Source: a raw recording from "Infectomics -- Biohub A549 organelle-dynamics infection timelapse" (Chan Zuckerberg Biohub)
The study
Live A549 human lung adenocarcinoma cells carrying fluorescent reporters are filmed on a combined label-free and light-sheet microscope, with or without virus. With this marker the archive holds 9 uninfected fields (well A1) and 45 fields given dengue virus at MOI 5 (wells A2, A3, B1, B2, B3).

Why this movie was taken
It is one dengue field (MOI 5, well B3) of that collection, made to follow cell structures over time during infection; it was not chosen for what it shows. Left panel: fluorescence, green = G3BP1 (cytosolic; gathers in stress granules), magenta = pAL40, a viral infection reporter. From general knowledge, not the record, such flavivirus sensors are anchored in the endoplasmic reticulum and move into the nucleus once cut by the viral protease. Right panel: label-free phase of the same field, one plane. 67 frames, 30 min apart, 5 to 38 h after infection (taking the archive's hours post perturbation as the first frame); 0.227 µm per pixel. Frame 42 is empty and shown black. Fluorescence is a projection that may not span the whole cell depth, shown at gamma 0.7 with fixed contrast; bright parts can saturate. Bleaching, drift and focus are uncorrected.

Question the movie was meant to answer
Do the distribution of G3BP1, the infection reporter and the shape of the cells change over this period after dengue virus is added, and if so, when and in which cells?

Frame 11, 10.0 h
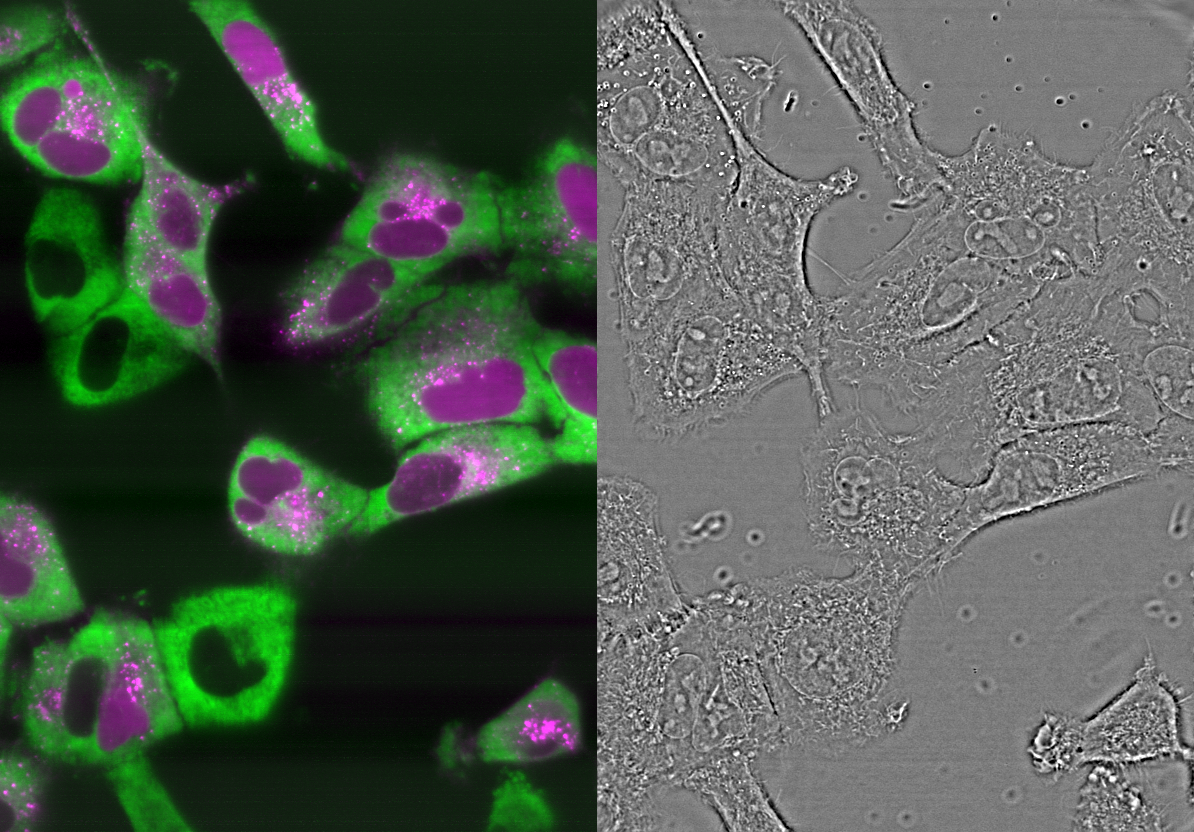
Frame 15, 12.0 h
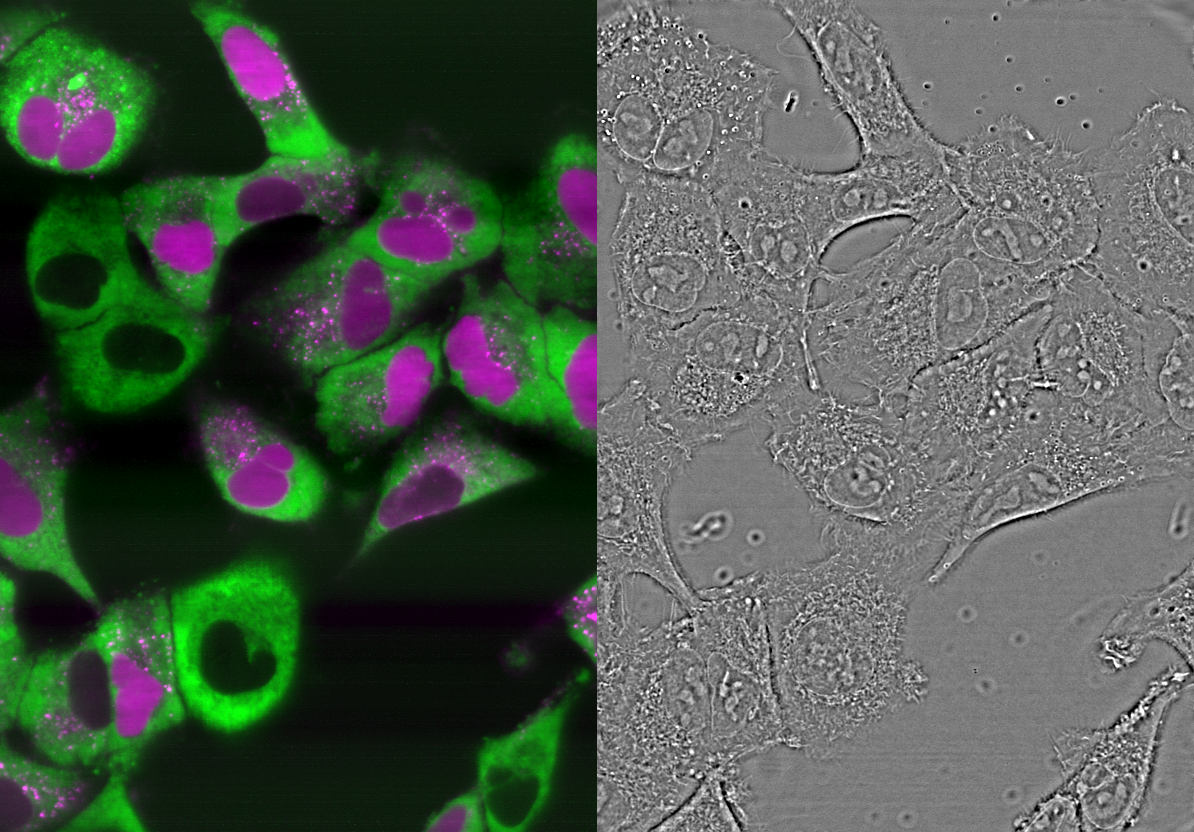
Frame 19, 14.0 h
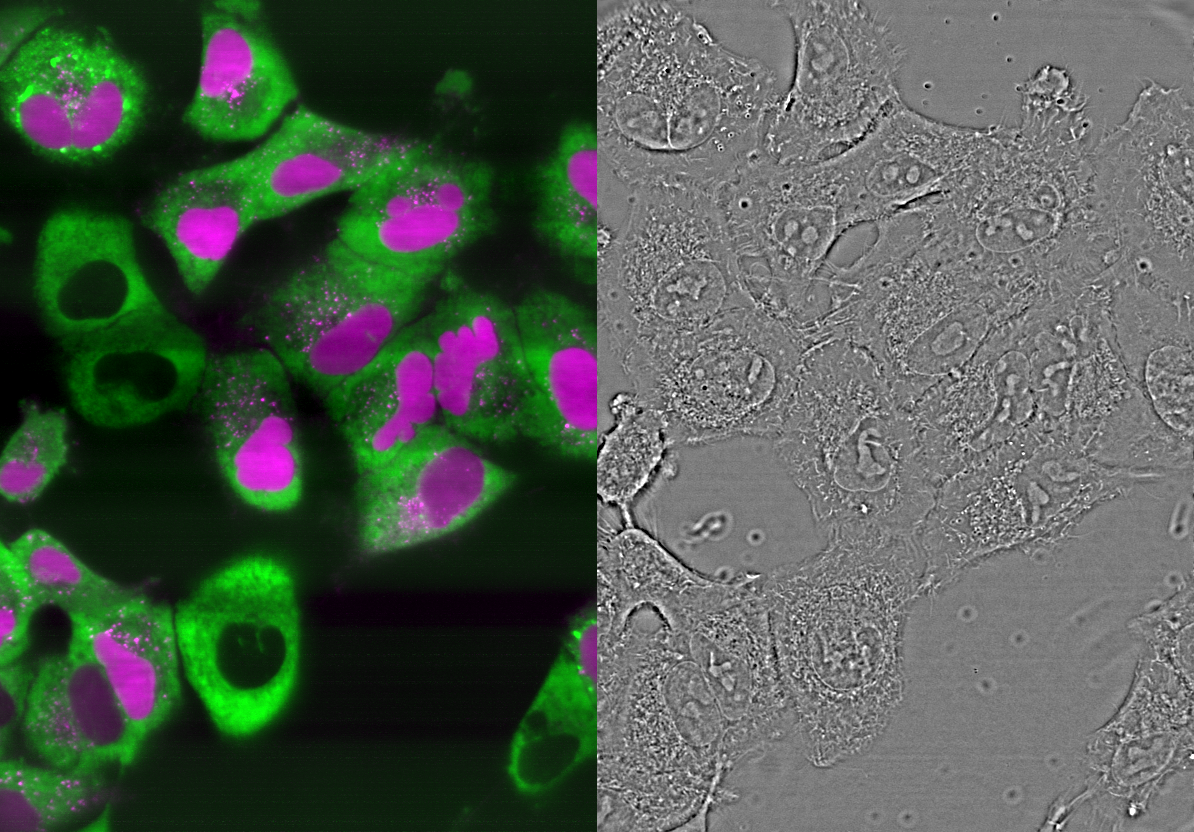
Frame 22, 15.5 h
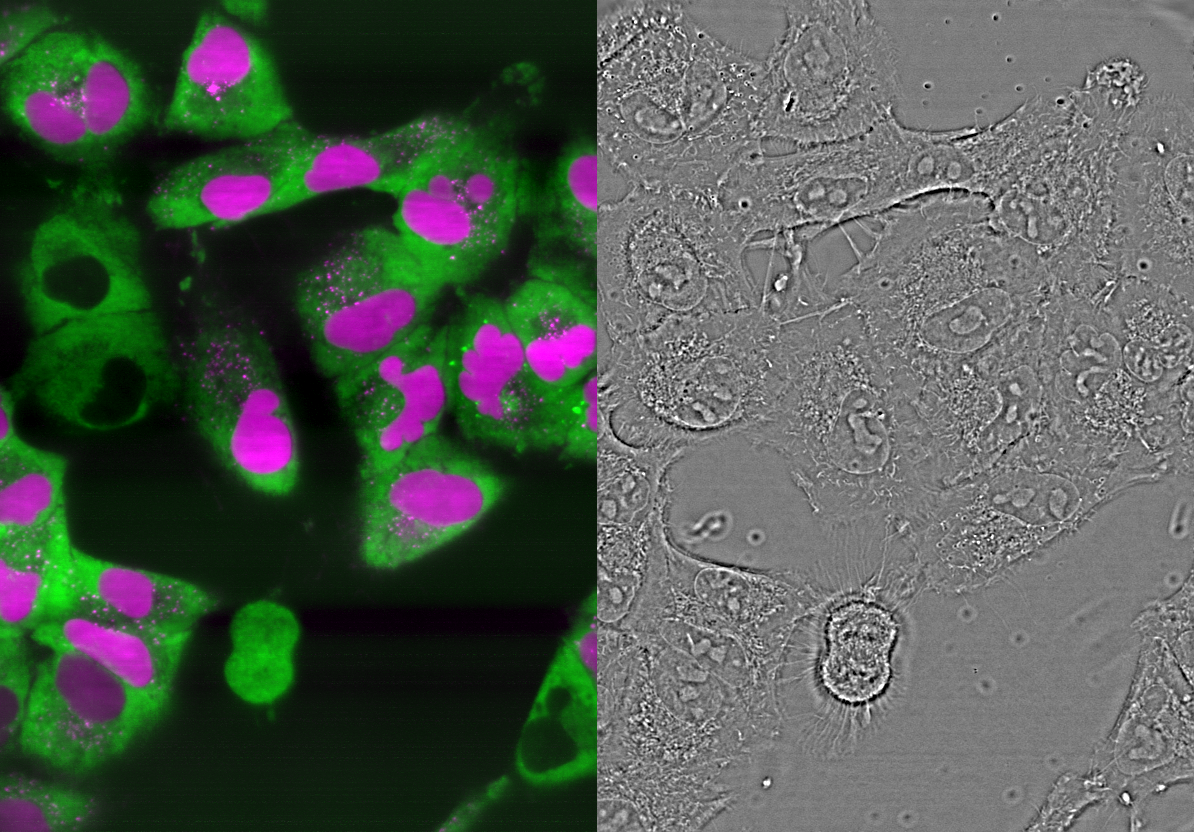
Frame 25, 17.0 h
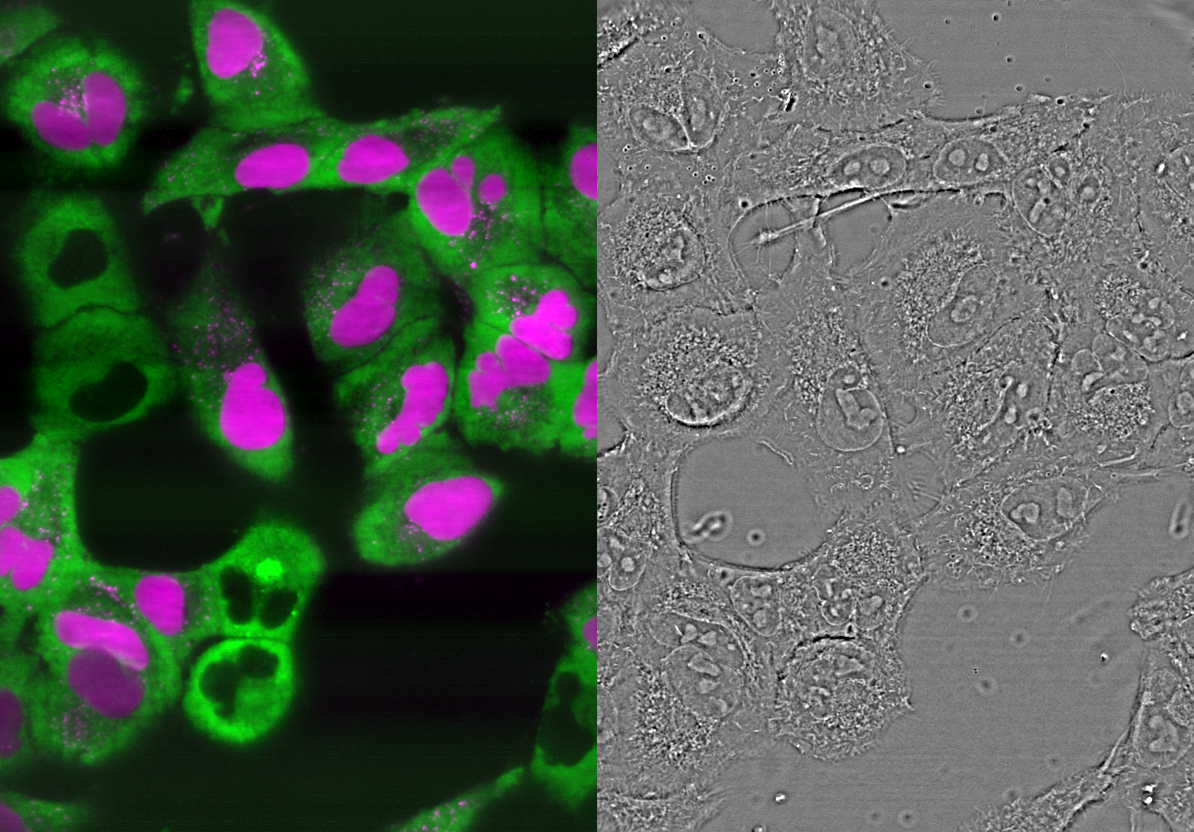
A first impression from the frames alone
A small nucleus swaps pAL40 for a compact G3BP1 body in the same half hour that G3BP1 puncta begin in that cell. Seen: between 11.5 and 12.0 h one small nuclear body loses pAL40 and a bright compact G3BP1 body takes its place. Small cytoplasmic G3BP1 puncta appear in the same interval, multiply to 14 h and are nearly gone by 15.5 h. Neighbours with equally bright nuclei keep G3BP1 diffuse. Known: ruptured micronuclei expose DNA to cytosolic sensors such as cGAS, and G3BP1 can bind and promote cGAS. Inference: freed reporter made the nucleus readable, so envelope rupture shows as reporter loss plus G3BP1 entry, and the exposed chromatin may have triggered a transient granule response. The order within the half hour is unresolved and this is one event.

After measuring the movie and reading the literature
Small nucleus replaced by a G3BP1 clump
In one dengue-exposed cell a small extra nucleus lost its infection reporter within half an hour, a dense clump of the stress-granule protein G3BP1 appeared in its place, and a roughly three-hour burst of G3BP1 granules began in that cell; whether one caused the other is untested.

What the claim most needs is missing: no DNA, envelope or cGAS label, no depth information and no faster sampling. The one test available, whether granule waves need a lost small nucleus, came out against a necessary link. This is one event, in one cell, in one of six movies.

The event itself is clear. A cell with two large nuclei carried one small extra nuclear body. From 10.0 to 11.5 h it held about twice the reporter of the main nuclei (0.59 rising to 0.85) and excluded G3BP1 (0.13 to 0.09, against 0.45 to 0.32 around it). At 12.0 h the reporter there was 0.22, just above its surroundings, and a clipped G3BP1 clump of about 10 µm² lay within about 2 µm of the former site. The phase outline was no longer clear. In that interval granules rose from a baseline of about 11 to 35, peaked at 51 at 12.5 h, and fell to 3 at 15.5 h. Field brightness was steady and frames were not repeated. The raw data are shown as a projection: overlap alone cannot remove the reporter from its own channel, but a small nucleus leaving the projected depth while a granule formed there could mimic the swap.

Envelope failure of a micronucleus, with G3BP1 condensing on its remains, is the best reading (about 65%, inferred). Three measurements count against it or its special nature. Large G3BP1 bodies also formed beside the intact main nuclei of this cell within an hour or so. The clump shrank and vanished with the granules, as a stress granule would. Some reporter remained above background.

The causal step is weaker (about 25%). All three other granule-forming cells picked out for close viewing made granules with no small nucleus seen to be lost: a reporter-negative B2 cell whose burst cleared by frame 18, an edge-cut B2 cell with an intact small nucleus, and a B1 cell whose small nuclei stayed reporter-filled. So rupture is not required, although it could still be one trigger, through DNA or, at least as plausibly, RNA.

The swap was not found again in the 72 brightest of 106 candidates from six movies or in 95 tracks from four dengue movies. True micronuclei were not counted, so there is no rate.

No paper comes with the record. The nearest paper opened links G3BP1 to cGAS on cytosolic chromatin in fixed senescent cells (PMC7536198). The live replacement with a granule wave was not found in the searches, most results of which were read only as abstracts.

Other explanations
These are not mutually exclusive, so the figures do not sum to one.

1. The granule wave was virus- or stress-driven and independent of the small nucleus, or both followed from one stress: about 55%. For: in B2 a cell without nuclear reporter went from no to many large granules between frames 12 and 13 and was clear by frame 18, with no small nucleus lost in view. A second B2 cell, cut by the image edge, had a wave at frames 11-14 with a large clump while a small nucleus stayed intact. A B1 cell with several small nuclei had granules at frame 33 and still had reporter-filled small nuclei at frames 36-38. Against: same half hour and nearly the same place as the reporter loss.

2. The clump is an ordinary large granule next to or over the site, not G3BP1 entering the nucleus: about 30%. For: similar bodies by the main nuclei, 2 µm offset, dissolves with the wave. Against: brightest and largest in the first frame, when the other spots are small.

3. Granules or translation stress came first and weakened the envelope: about 15%. Against: no rise at 11.5 h (11 spots, baseline about 11), but sampling is 30 min.

4. Projection: the small nucleus left the projected depth, or lies under the clump: about 10%. Overlap alone does not explain the separate-channel reporter loss; leaving the depth would. Against: no reporter-filled small body is seen again in following frames.

5. Fusion with a main nucleus: about 5%. Main-nuclear pAL40 rose 0.365 to 0.433, but was already rising.

6. Not a nucleus: about 7%; no DNA stain.

7. Frame, bleaching or scaling artefact: under 2%.

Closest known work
Nearest opened: PMC7536198 (passages). G3BP1 promotes cGAS association with cytosolic chromatin fragments in senescent WI-38 cells. Same: G3BP1 linked functionally to cytosolic chromatin. Differs: fixed cells, knockdown, senescence; the passages read show neither G3BP1 replacing nuclear content nor a granule wave. What is left as new: one live event in which a small nuclear body's reporter is replaced by a G3BP1 clump as a granule wave starts.

PMC12161462 (opened, keyword passages): commentary on micronuclei as a source of double-stranded RNA. The primary paper was not found.

PMC10686833 (opened, keyword search only): stress granules plug damaged endolysosomes; no match for nucleus, nuclear envelope or micronucleus.

Abstracts or openings only, not opened: PMC9894866 (micronucleus rupture is permissive but not sufficient for cGAS); PMC10837050 (micronuclei are not potent inducers of cGAS/STING, against the cGAS trigger); PMC12839087 and PMC13431489 (cytosolic DNA and stress granules or G3BP1); PMC8080619 (review of micronucleus rupture); PMC11445188 (live imaging of micronuclear rupture).

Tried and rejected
A first bright-body detector gave hundreds of false hits. A first swap screen returned no output, apparently a time-out, and was rewritten. The low-threshold spot count (73 to 111, against a reference of 302 to 340 elsewhere) mixed texture and reporter with granules; a stricter count was used. Whole-field counts are contaminated, for example by bright cells and surface texture in uninfected A1, so no infected-versus-control comparison is made.

Possible repeats in the main movie rejected: the ball in the reporter-negative daughter cell from about 17 h and the juxtanuclear bodies at 20-23 h, because no reporter-filled small nucleus is lost. The ball follows a division giving lobed nuclei, so G3BP1 on stray chromatin cannot be excluded there.

